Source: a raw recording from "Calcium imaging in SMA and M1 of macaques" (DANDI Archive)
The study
The authors used AAVs to express the calcium indicator GCaMP6f, mainly in projection neurons, in deep layers of the supplementary motor area (SMA) or primary motor cortex (M1) of rhesus macaques. They imaged through an implanted gradient-index lens with a head-mounted one-photon miniscope, at rest or during reaching to touchscreen targets for reward.

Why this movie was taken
It is one of many recordings made to compare neuronal activity between rest and reaching, and to look for synchrony or repeating sequences. This one is M1 of awake male macaque U, 4 years old, in a reaching session; reach times are not in the file. Left: raw fluorescence, mostly out-of-focus glow; GCaMP6f brightens as calcium rises with firing. Right: same field, dF/F above each pixel's 25th percentile, band-passed to remove glow, black 0 to white +2.0%. Active neurons should be bright spots; fine speckle is noise, and tissue movement can outline vessels or steady spots. The excerpt, placed around one randomly chosen event from the authors' table, runs 0 to 29.8 s in 150 frames, about 0.2 s apart (2 raw frames averaged, pixels binned 4x4). One blank frame was replaced by its nearest good frame. Motion and bleaching are uncorrected; scale is not recorded.

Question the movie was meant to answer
Which M1 neurons, if any, change in calcium during a reaching session, when, and are they active together or separately?

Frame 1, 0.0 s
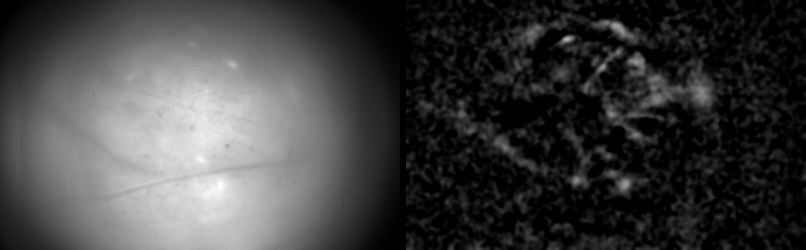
The tissue is deep-layer primary motor cortex of an awake macaque, where AAV-delivered GCaMP6f sits mainly in projection neurons, cells whose axons carry motor output to other cortical areas, subcortical targets and the spinal cord. When such a neuron fires, voltage-gated channels admit calcium, which binds GCaMP6f and brightens it. In other preparations, the signal rises within a few hundred milliseconds and fades over about a second as calcium is pumped out, so a burst should appear as a fast rise and slower decay in one fixed soma. The recording probes which neurons do this during a reaching session, and whether they fire together.

At the start, blood vessels cross a broad glow, where haemoglobin absorbs light and out-of-focus cells and neuropil contribute diffuse fluorescence. A few compact bright spots, including one just beside the long lower vessel, are probably somata with strong expression or high resting calcium. That spot is also modestly raised in dF/F, as is another lying along the vessel. However, raised signal also traces vessel-like lines and arcs, a pattern better explained by slight brain movement or blood-volume change than by firing. A single frame gives no time course, so no neuron can yet be called active.

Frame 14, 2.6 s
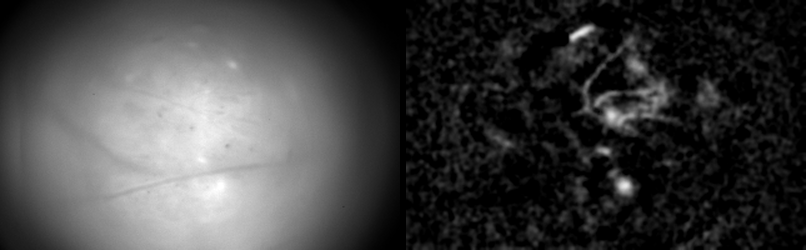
The best candidate for a firing neuron is the bright soma below the long vessel. Its GCaMP6f signal is weak at 0.4 s, strong by 0.8 to 1.2 s, low again at 2.2 s and high at 2.6 s, always in the same place. This fits two bursts of calcium entry with clearance between them, although brain pulsation could also modulate a spot this bright.

A second compact source, in the central field, appears by 0.8 s and is strongest around 2.2 s, when the first is weak. If both are neurons, they are not firing in lockstep. The second lies where vessel-like lines meet and has no distinct soma in the raw fluorescence, so it is less certain.

Near the upper edge, a bright streak shifts along an arc between 1.8 and 2.6 s. A soma cannot travel like this, so it is probably vascular, perhaps a plasma gap between red cells, or an edge exposed by tissue movement. The changing vessel outlines elsewhere also suggest movement or blood flow.

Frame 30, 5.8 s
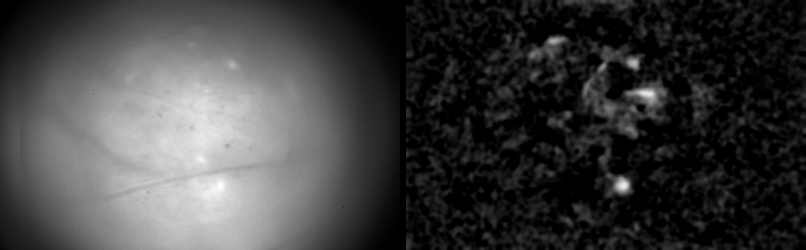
The soma below the long vessel now holds its calcium high rather than pulsing: its GCaMP6f signal stays raised in every view from 2.6 to 5.8 s, strongest around 3.6 to 4.6 s. A single short burst should have largely cleared by then, so the neuron is probably firing repeatedly, though a slow focus shift could also hold up so bright a spot.

A third candidate, the bright soma in the upper field, follows a similar course: dim at 2.0 to 2.4 s, back at 2.6 s, then raised with fluctuations to 5.8 s. The two may share a slow rise in activity, although a common focus or blood change could lift both.

The central source spreads into a broad patch by 3.6 to 4.2 s and fades by 5.8 s, more like out-of-focus neurons or neuropil than one soma. Beside it, a streak runs from the bend of a hairpin-like capillary outward along its upper limb between 5.2 and 5.8 s, as a plasma gap between red cells would.

On the upper arc, each streak crosses in the same direction in roughly 1.5 s, with new ones entering behind at 3.2, 3.8 and 5.6 s. That favours successive plasma gaps in one-way capillary flow.

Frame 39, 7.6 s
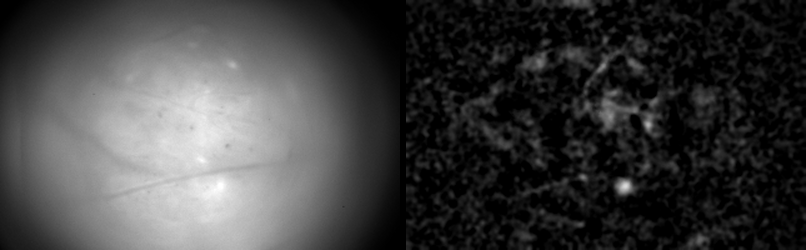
The soma below the long vessel lets its calcium fall and then rises again, so its firing was probably not continuous. GCaMP6f dims there from 5.8 s to a small, weak spot at 6.8 s, is back by 7.0 s and stays bright to 7.6 s. That slow fall and quick return in one fixed place fits a pause in firing followed by a new burst. By 7.6 s a faint outline of the vessel is also visible, so tissue movement may add to the later brightness.

The third candidate fades between 5.8 and 6.8 s and does not join that recovery, which suggests separate activity. A spot at the edge of the soma just above the vessel grows from 6.0 to 6.6 s, while the lower soma is falling, and fades by 6.8 s. It could be a short burst, but its centre lies slightly off the soma, so neighbouring neuropil or a small vessel remains possible.

In the central field, the streak is lost by 6.4 s, and a diffuse patch peaks near 7.2 s. Dark voids appear beside it and the curved line above persists, favouring blood or movement, perhaps with neuropil activity.

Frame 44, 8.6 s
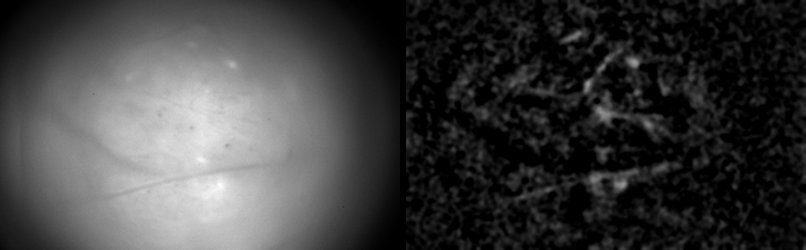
The soma below the long vessel is clearing its calcium: its GCaMP6f signal is strong at 7.6 to 7.8 s, falls through 8.0 and 8.2 s, and is weak by 8.4 to 8.6 s. A decline over most of a second in one fixed place fits the end of the burst proposed earlier.

The third candidate, the bright soma in the upper field, does the reverse. It is faint at 7.6 s, rises to a compact spot by 8.2 s and is still raised at 8.6 s. If both changes reflect firing, these neurons are alternating here rather than firing together, though the arc beside the upper soma means movement could contribute.

Blood or tissue movement is prominent. The left vessel's course carries a bright streak at 7.8 s but a dark band by 8.4 s, and the long vessel is outlined at 8.0, 8.2 and 8.6 s. Two patches conspicuous at 8.2 s, one far left and one beside the lower soma, lack a stable, soma-like shape and place, so neither counts as a new active neuron.

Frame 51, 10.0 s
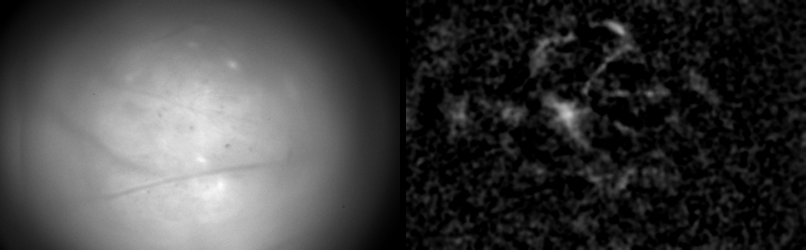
Both leading candidate neurons spend this interval at low calcium. The upper soma loses the rise it had at 8.6 s, fading through 9.0 s and blending into background by 9.2 s, as expected after a brief burst. The soma below the long vessel shows only a small, wavering spot, faintly back at 9.6 s and lost in a diffuse haze by 10.0 s, too little to call a new burst.

The upper-edge streak reappears at the start of its arc at 8.8 s, then advances at each view toward the upper soma's side until 10.0 s, reaching the apex in about 1 s. This ordered travel fits one-way capillary flow, with each reappearance a new plasma gap between red cells.

In the central field, a small spot at 9.8 s becomes a broad patch by 10.0 s, beside the earlier central source. Neuropil or out-of-focus neurons could rise this fast, but without a matching soma, and with weaker patches alongside, blood or movement remains possible.

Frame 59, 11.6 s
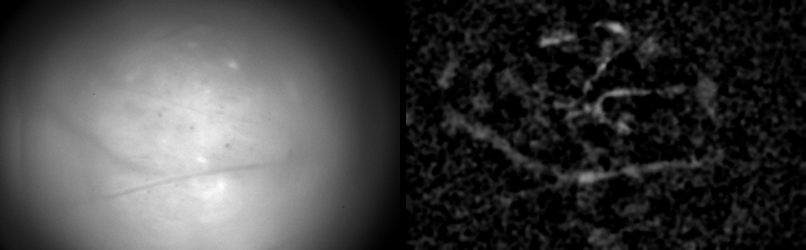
Neither leading candidate neuron fires detectably here: the upper soma and the one below the long vessel show no distinct GCaMP6f rise.

The central patch does have a calcium-like time course. After its abrupt appearance by 10.0 s, it dims and spreads at 10.2 s, shrinks to a small spot by 10.6 to 10.8 s and is gone by 11.4 s. A fast rise and roughly one-second fall fit activity in neuropil or an out-of-focus neuron, but blood or movement is not excluded, since thin branching lines, probably capillaries, run right beside it and sharpen as it fades.

Blood flow looks clearer. A new streak is on the upper arc by 10.4 s, advances in order to its far end by 11.4 s, and another appears behind it, supporting successive plasma gaps moving one way.

By 11.6 s the left and long vessels brighten together along their lengths, including a spot that matches no soma. Movement or a shared drop in blood absorption explains this better than firing.

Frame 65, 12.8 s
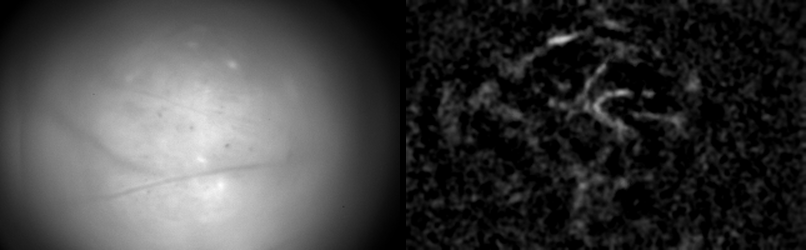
Capillary blood flow, rather than neuronal firing, dominates this interval. In the central field, a hairpin-like capillary loop and its branches stay in place while brightness redistributes along them: the upper limb is strong at 11.8 s, the lower limb at 12.2 s and the bend at 12.4 to 12.6 s. Red cells absorb light and plasma gaps let more of the background GCaMP6f glow through, so changing red-cell spacing probably explains this, with small focus shifts adding to it. Such vascular changes make the earlier central "sources" weaker evidence for neurons.

On the upper arc, the streak moves forward from 11.8 to 12.2 s, then another appears behind it by 12.4 s and edges forward by 12.8 s, again fitting successive gaps travelling one way.

The left and long vessels lose their shared brightening within about a second, as expected of passing movement or a blood-volume change. The soma below the long vessel shows only faint flickers, and the upper soma no distinct rise, so neither neuron detectably fires.

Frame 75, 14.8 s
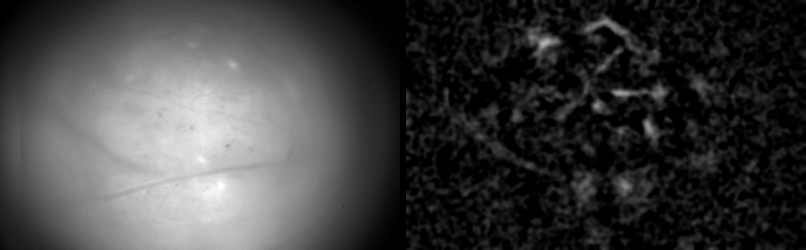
The soma below the long vessel shows another modest calcium rise, ending its quiet spell. Its GCaMP6f signal appears by 13.0 s, peaks at 13.4 s, weakens by 14.2 s and remains raised to 14.8 s. A quick rise and slower partial decay in one fixed place fit a short burst, with perhaps a little later firing. The long vessel is faintly outlined from 13.4 to 14.4 s, however, so movement may contribute. The upper soma shows no distinct rise, so there is still no sign of joint firing.

Capillary flow continues. On the upper arc, one streak reaches the apex by about 13.4 s, and two brighter ones follow in file, the first past the apex by 14.6 s and the second nearing it at 14.8 s. The hairpin loop's lower limb loses most of its signal by 13.8 s, then the bend empties while the upper limb's outer part stays bright at 14.8 s. A plasma gap passing from lower to upper limb would probably do this.

The left vessel flips from dark at 14.4 s to bright at 14.8 s, favouring movement or blood-volume change.

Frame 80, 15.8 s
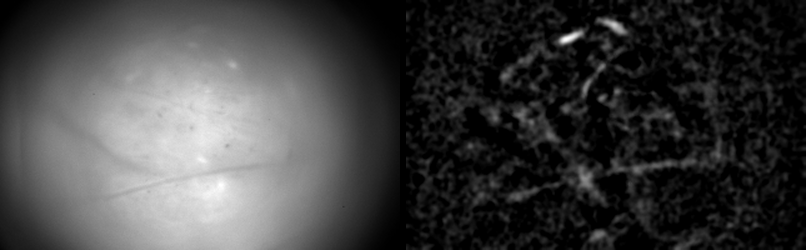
Red-cell flow is now the clearest process, and the soma below the long vessel finishes clearing its calcium. That soma's GCaMP6f signal shrinks at 15.0 s, is faint by 15.2 s and is lost by 15.6 s, which fits the end of the burst that began near 13.0 s. The upper soma shows no distinct rise.

On the upper arc, one streak advances at every view from 15.0 to 15.8 s, passing the apex, while a second enters behind it at 15.4 s and follows at similar spacing. Two features travelling in file along one path strongly favour plasma gaps between red cells in a capillary. In the hairpin loop, signal moves outward along the upper limb and has faded by 15.4 s, keeping the lower-to-upper direction; a short streak at 15.6 s lies on a neighbouring branch.

The long vessel and a branch at its far right brighten from 15.4 s, and a patch peaks at a vessel junction at 15.8 s. Without a matching soma, movement or blood-volume change is likelier than firing.

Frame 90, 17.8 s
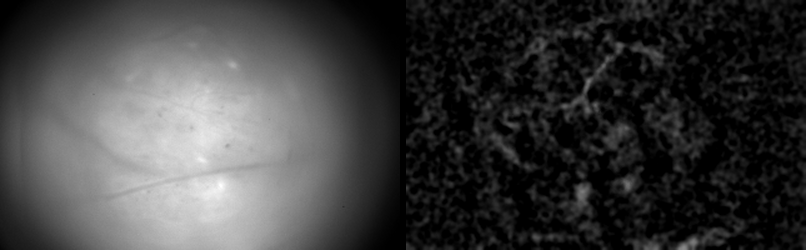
The soma below the long vessel produces its clearest brief calcium rise since 13.4 s. Its GCaMP6f signal is weak at 16.2 to 16.4 s and lost in diffuse haze at 16.8 s, then becomes compact by 17.2 s, peaks at 17.4 s and has partly decayed by 17.8 s. That course fits a short burst. The long vessel, outlined until 16.8 s, is no longer visible at the peak, so movement is a weaker explanation than for the earlier rises.

A patch beside this soma comes and goes, present at 17.2 s, absent at 17.4 s and back at 17.8 s. Calcium clears too slowly for such switching, so pulsation or blood absorption is more likely than a second, synchronised neuron. The upper soma shows no distinct rise.

On the upper arc, a plasma gap probably advances from 16.4 s past the apex by 17.4 s, with a fainter one behind. By 17.8 s both bright streaks are gone, while the nearby capillary branch is faintly outlined, suggesting changed red-cell spacing.

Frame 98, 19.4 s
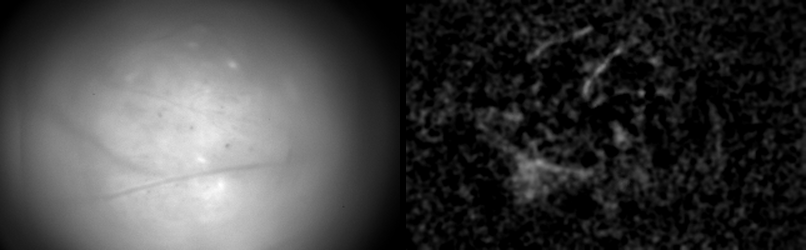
The soma below the long vessel clears the calcium left from its 17.4 s burst, though unevenly. Its GCaMP6f signal dips at 18.0 s, is compact again at 18.4 s, nearly lost by 18.8 s and briefly back at 19.0 to 19.2 s. These small returns could be a little added firing, but they are no larger than pulsation might produce.

A vascular or movement event then dominates. At 18.8 s the left vessel abruptly turns dark with a bright lower edge that continues along the long vessel; by 19.2 s its course is bright, and at 19.4 s its end sits in a broad glowing patch. Dark-bright pairing along a vessel and reversal within half a second favour brain shift or blood-volume change, though neuropil may contribute to the patch. A short bright mark near the soma just above the long vessel at 18.8 s lies clear of that soma, so neither it nor the upper soma shows a distinct rise.

In the capillaries, signal shifts between neighbouring branches, and the upper-arc streak returns by 19.2 s, probably as red-cell spacing changes.

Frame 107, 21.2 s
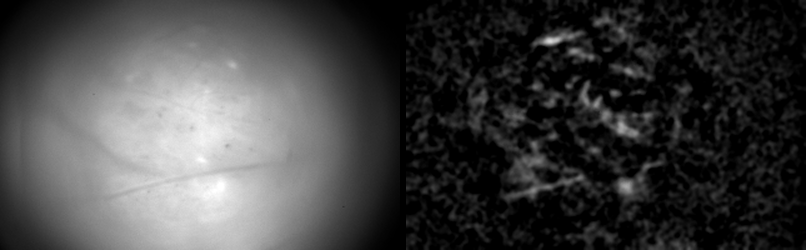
The soma below the long vessel probably starts a new burst at the end of this interval. Its GCaMP6f signal is absent at 20.0 to 20.4 s, at most faint at 20.8 s, and a compact spot by 21.2 s. Only the rise is visible, and a short vessel segment beside it brightens at the same time, so a decay in place is needed to separate firing from movement. The upper soma shows no distinct rise.

Before that, the vascular disturbance lasts longer than a passing pulse. The patch where the left and long vessels meet is strongest at 20.0 to 20.4 s and fades by 20.8 s, while the long vessel brightens along its course. This coupling favours a slow brain or focus shift or reduced blood absorption, with neuropil possible.

Fine capillary branches sharpen together at 20.0 to 20.6 s, then break up. The upper-arc streak barely advances from 20.4 to 20.8 s, suggesting slowed red-cell flow, before a brighter streak appears farther back. A central patch grows by 21.2 s, but it is elongated in line with a capillary, so it is not clearly neuronal.

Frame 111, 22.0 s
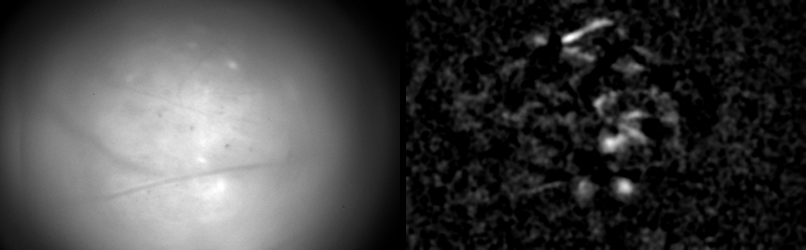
The soma below the long vessel probably fires two bursts in quick succession. Its GCaMP6f signal stays compact at 21.4 s, weakens through 21.6 and 21.8 s, then is at its strongest of this interval at 22.0 s. The vessel outline fades meanwhile, so movement explains the second rise less well than the first, though its decay is still to be seen.

At 22.0 s two other patches brighten with it: a rounder one beside the soma, faint at 21.6 s and smeared at 21.8 s, and a central one that appears abruptly next to the capillary loop. This is the best hint so far of joint activity, perhaps out-of-focus neurons or neuropil. However, neither matches a distinct raw soma, and dark voids open around them, so a shared focus or blood change could produce the coincidence. The upper soma shows no distinct rise.

On the upper arc, the streak lengthens and moves forward from 21.6 to 22.0 s, suggesting red-cell flow has resumed after the slowing.

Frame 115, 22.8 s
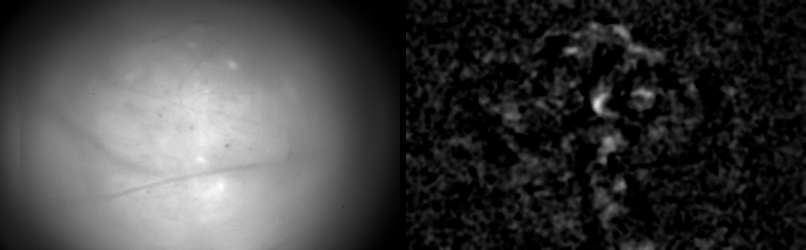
The soma below the long vessel clears calcium after its 22.0 s peak: its GCaMP6f signal falls at each view from 22.2 s, losing half its rise in roughly 0.7 s and leaving only a faint remnant at 22.8 s. This decay in place supports a brief burst, although the fine capillaries look sharper in raw fluorescence by 22.8 s, so a focus shift may exaggerate the fall.

The hint of joint activity at 22.0 s now looks weak. The rounder patch beside that soma is gone by 22.2 s, faster than GCaMP6f normally decays, so blood or movement probably produced it. The central patch fades more gradually but breaks into irregular, branching shapes, leaving neuropil possible. The upper soma again shows no distinct rise.

On the upper arc, the streak reaches the apex by 22.4 s and passes it by 22.6 s, confirming renewed red-cell flow. The hairpin loop is traced along both limbs at 22.4 s, then its bend dominates through 22.8 s, probably as red-cell spacing changes.

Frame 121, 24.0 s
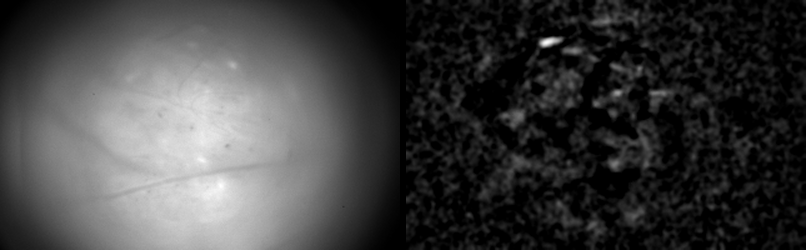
Red-cell flow through the hairpin capillary loop can now be followed. A bright streak fills the bend at 22.8 s, enters the upper limb at 23.0 s and moves outward at each view, reaching the limb's outer part by 23.8 s. This ordered travel strongly favours a plasma gap between red cells. On the upper arc, a strong streak appears abruptly at 24.0 s, probably another gap arriving.

The soma below the long vessel finishes clearing: its faint GCaMP6f remnant is lost by 23.6 s, with no new burst. The upper soma probably gives a small calcium rise as this happens. A spot in the same place as its earlier rises is clear from 23.0 to 23.4 s, weaker by 23.6 s and almost gone by 24.0 s. A rise with this roughly one-second course fits a brief burst, separate from the lower soma's, though capillaries crossing beside it could contribute.

The left vessel is outlined from 23.2 to 23.6 s and fades by 24.0 s, favouring movement or blood-volume change. The central patch dwindles gradually, leaving neuropil possible.

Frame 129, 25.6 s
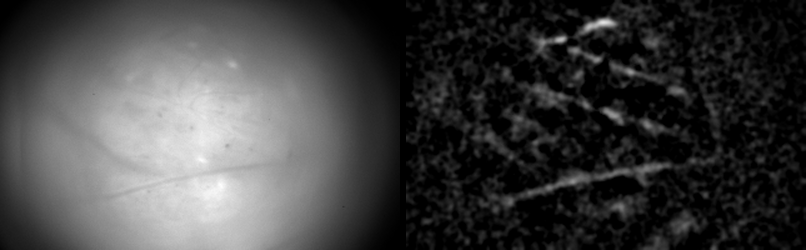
Capillary flow and a field-wide vascular or movement event dominate, and neither leading candidate neuron detectably fires. The soma below the long vessel shows no compact GCaMP6f rise while the vessel beside it brightens, and the upper soma stays indistinct from a capillary line running past it.

On the upper arc, the gap that arrived at 24.0 s reaches the apex by 24.8 s and is past it by 25.0 s. A second enters behind at 24.8 s and nears the apex by 25.6 s, with a third following. Files of plasma gaps are therefore still passing, roughly 0.8 s apart. In the hairpin loop, a small bright spot moves outward along the upper limb from 24.0 to 25.0 s, repeating the earlier direction; a firing soma would not travel.

The long vessel is outlined unevenly from 24.6 s, then brightens along most of its length at 25.6 s, as several roughly parallel fine vessels sharpen across the central field. Such simultaneous change favours a brain or focus shift, or reduced blood absorption, over synchronised firing.

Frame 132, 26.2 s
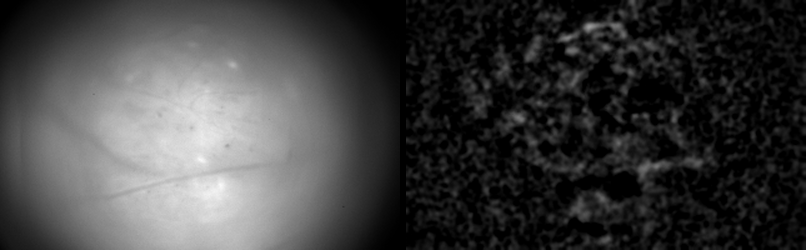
The field-wide disturbance breaks up over this interval, and neither leading candidate neuron detectably fires. The long vessel loses its continuous brightening by 25.8 s and keeps only a far segment at 26.2 s. The left vessel brightens at 25.8 s, fades by 26.0 s and is almost lost by 26.2 s. Such rapid exchange between vessels favours a passing brain or focus shift, or changing blood absorption.

The soma below the long vessel lies inside a dark void at every view, so its GCaMP6f signal is at or below local background. Low calcium fits, but the same disturbance could also dim it. Beside it, a patch smeared at 25.8 s becomes compact at 26.0 s and disperses by 26.2 s, too fast for normal GCaMP6f decay and without a fixed soma. The upper soma shows no distinct rise.

On the upper arc, two plasma gaps edge forward, then nearly join by 26.0 s and weaken by 26.2 s, probably because red-cell spacing or focus has changed.

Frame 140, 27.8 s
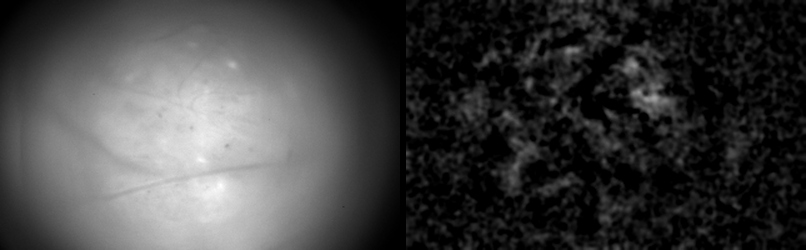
The capillaries, not a clearly identified neuron, drive most of this interval, as several probably refill with red cells. The upper arc loses its bright streaks after 26.4 s and stands out as a dark line by 27.8 s. From 27.0 s a dark band also opens along a slanting capillary in the upper-central field, and by 27.6 to 27.8 s it extends into the hairpin loop. Densely spaced red cells would absorb the glow this way, though a focus shift could sharpen these vessels too.

Flow in the loop has not stopped: from 27.0 s a small bright spot steps outward along the upper limb and merges with a broad patch there, brightest at 27.8 s. The spot behaves like a plasma gap; the wider patch could include neuropil or out-of-focus neurons, but it has no distinct soma.

The upper soma brightens at 27.8 s, in the same place as its earlier rises, so its decay must be seen. The soma below the long vessel shows no compact GCaMP6f rise. A vessel spot at 26.4 s and a central patch at 26.8 s vanish by the next view, too fast for normal GCaMP6f decay.

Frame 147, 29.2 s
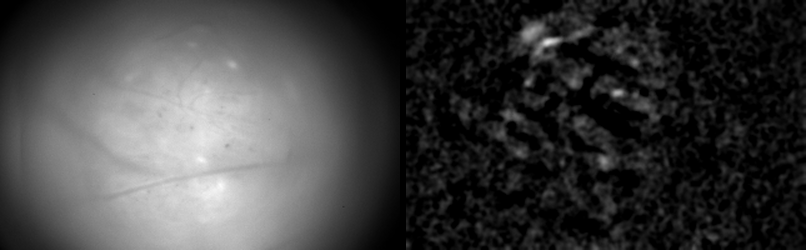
Red-cell redistribution in the capillaries still dominates. Dark bands persist along the slanting capillary and hairpin loop, the long vessel also darkens near 28.8 s, and by 29.2 s several parallel fine branches are dark, as denser red cells or a focus shift would produce. On the loop's upper limb, the patch's bright core at 28.0 s is probably the plasma gap reaching the outer end. Small dark spots then edge outward from 28.8 to 29.0 s, and a bright spot behind them moves the same way by 29.2 s, probably red-cell clusters followed by another gap. The rest of the patch breaks up by 28.8 s, so little of it need be neuropil.

The upper soma dims by 28.2 to 28.4 s, brightens again at 28.6 to 29.0 s and is falling at 29.2 s. Two small rises in one fixed place fit weak, repeated firing, though the changing background allows a focus effect.

The soma just above the long vessel begins a rise by 29.2 s, whereas the one below shows no compact rise, only a diffuse patch beside it at 28.6 s. Beside the upper arc, a diffuse patch at 29.0 s becomes compact with a bright streak at 29.2 s.

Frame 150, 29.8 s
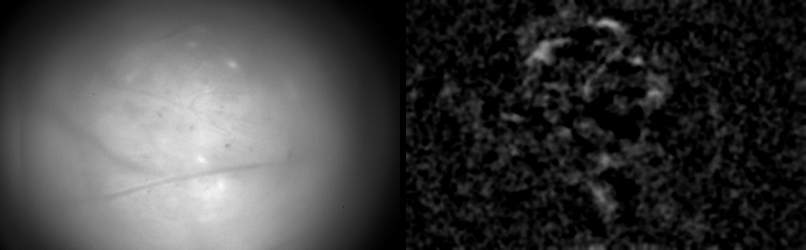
The soma just above the long vessel holds a calcium rise in one fixed place from 29.2 to 29.8 s. This is its clearest rise, centred on the soma and strongest of the excerpt for that cell, and it fits modest firing, but the movie ends before a clear decay. The upper soma, still fading from its last rise, flickers slightly clearer at 29.8 s. The soma below the vessel stays in a dark void, while an elongated patch appears beside it, too offset to count as its firing.

Capillary flow is clearer. The upper-arc streak advances at every view and passes the apex by 29.8 s, while the hairpin loop's bright spot moves outward along the upper limb, both as plasma gaps would. The patch beside the arc is compact at 29.6 s, then dims and extends along the arc, suggesting another gap entering, with neuropil possible.

Across the excerpt, one soma gives the best evidence of repeated bursts. The upper soma shares its slow early rise but later brightens at other times, so synchronised firing is not convincingly shown. Without reach times, none can be tied to reaching.

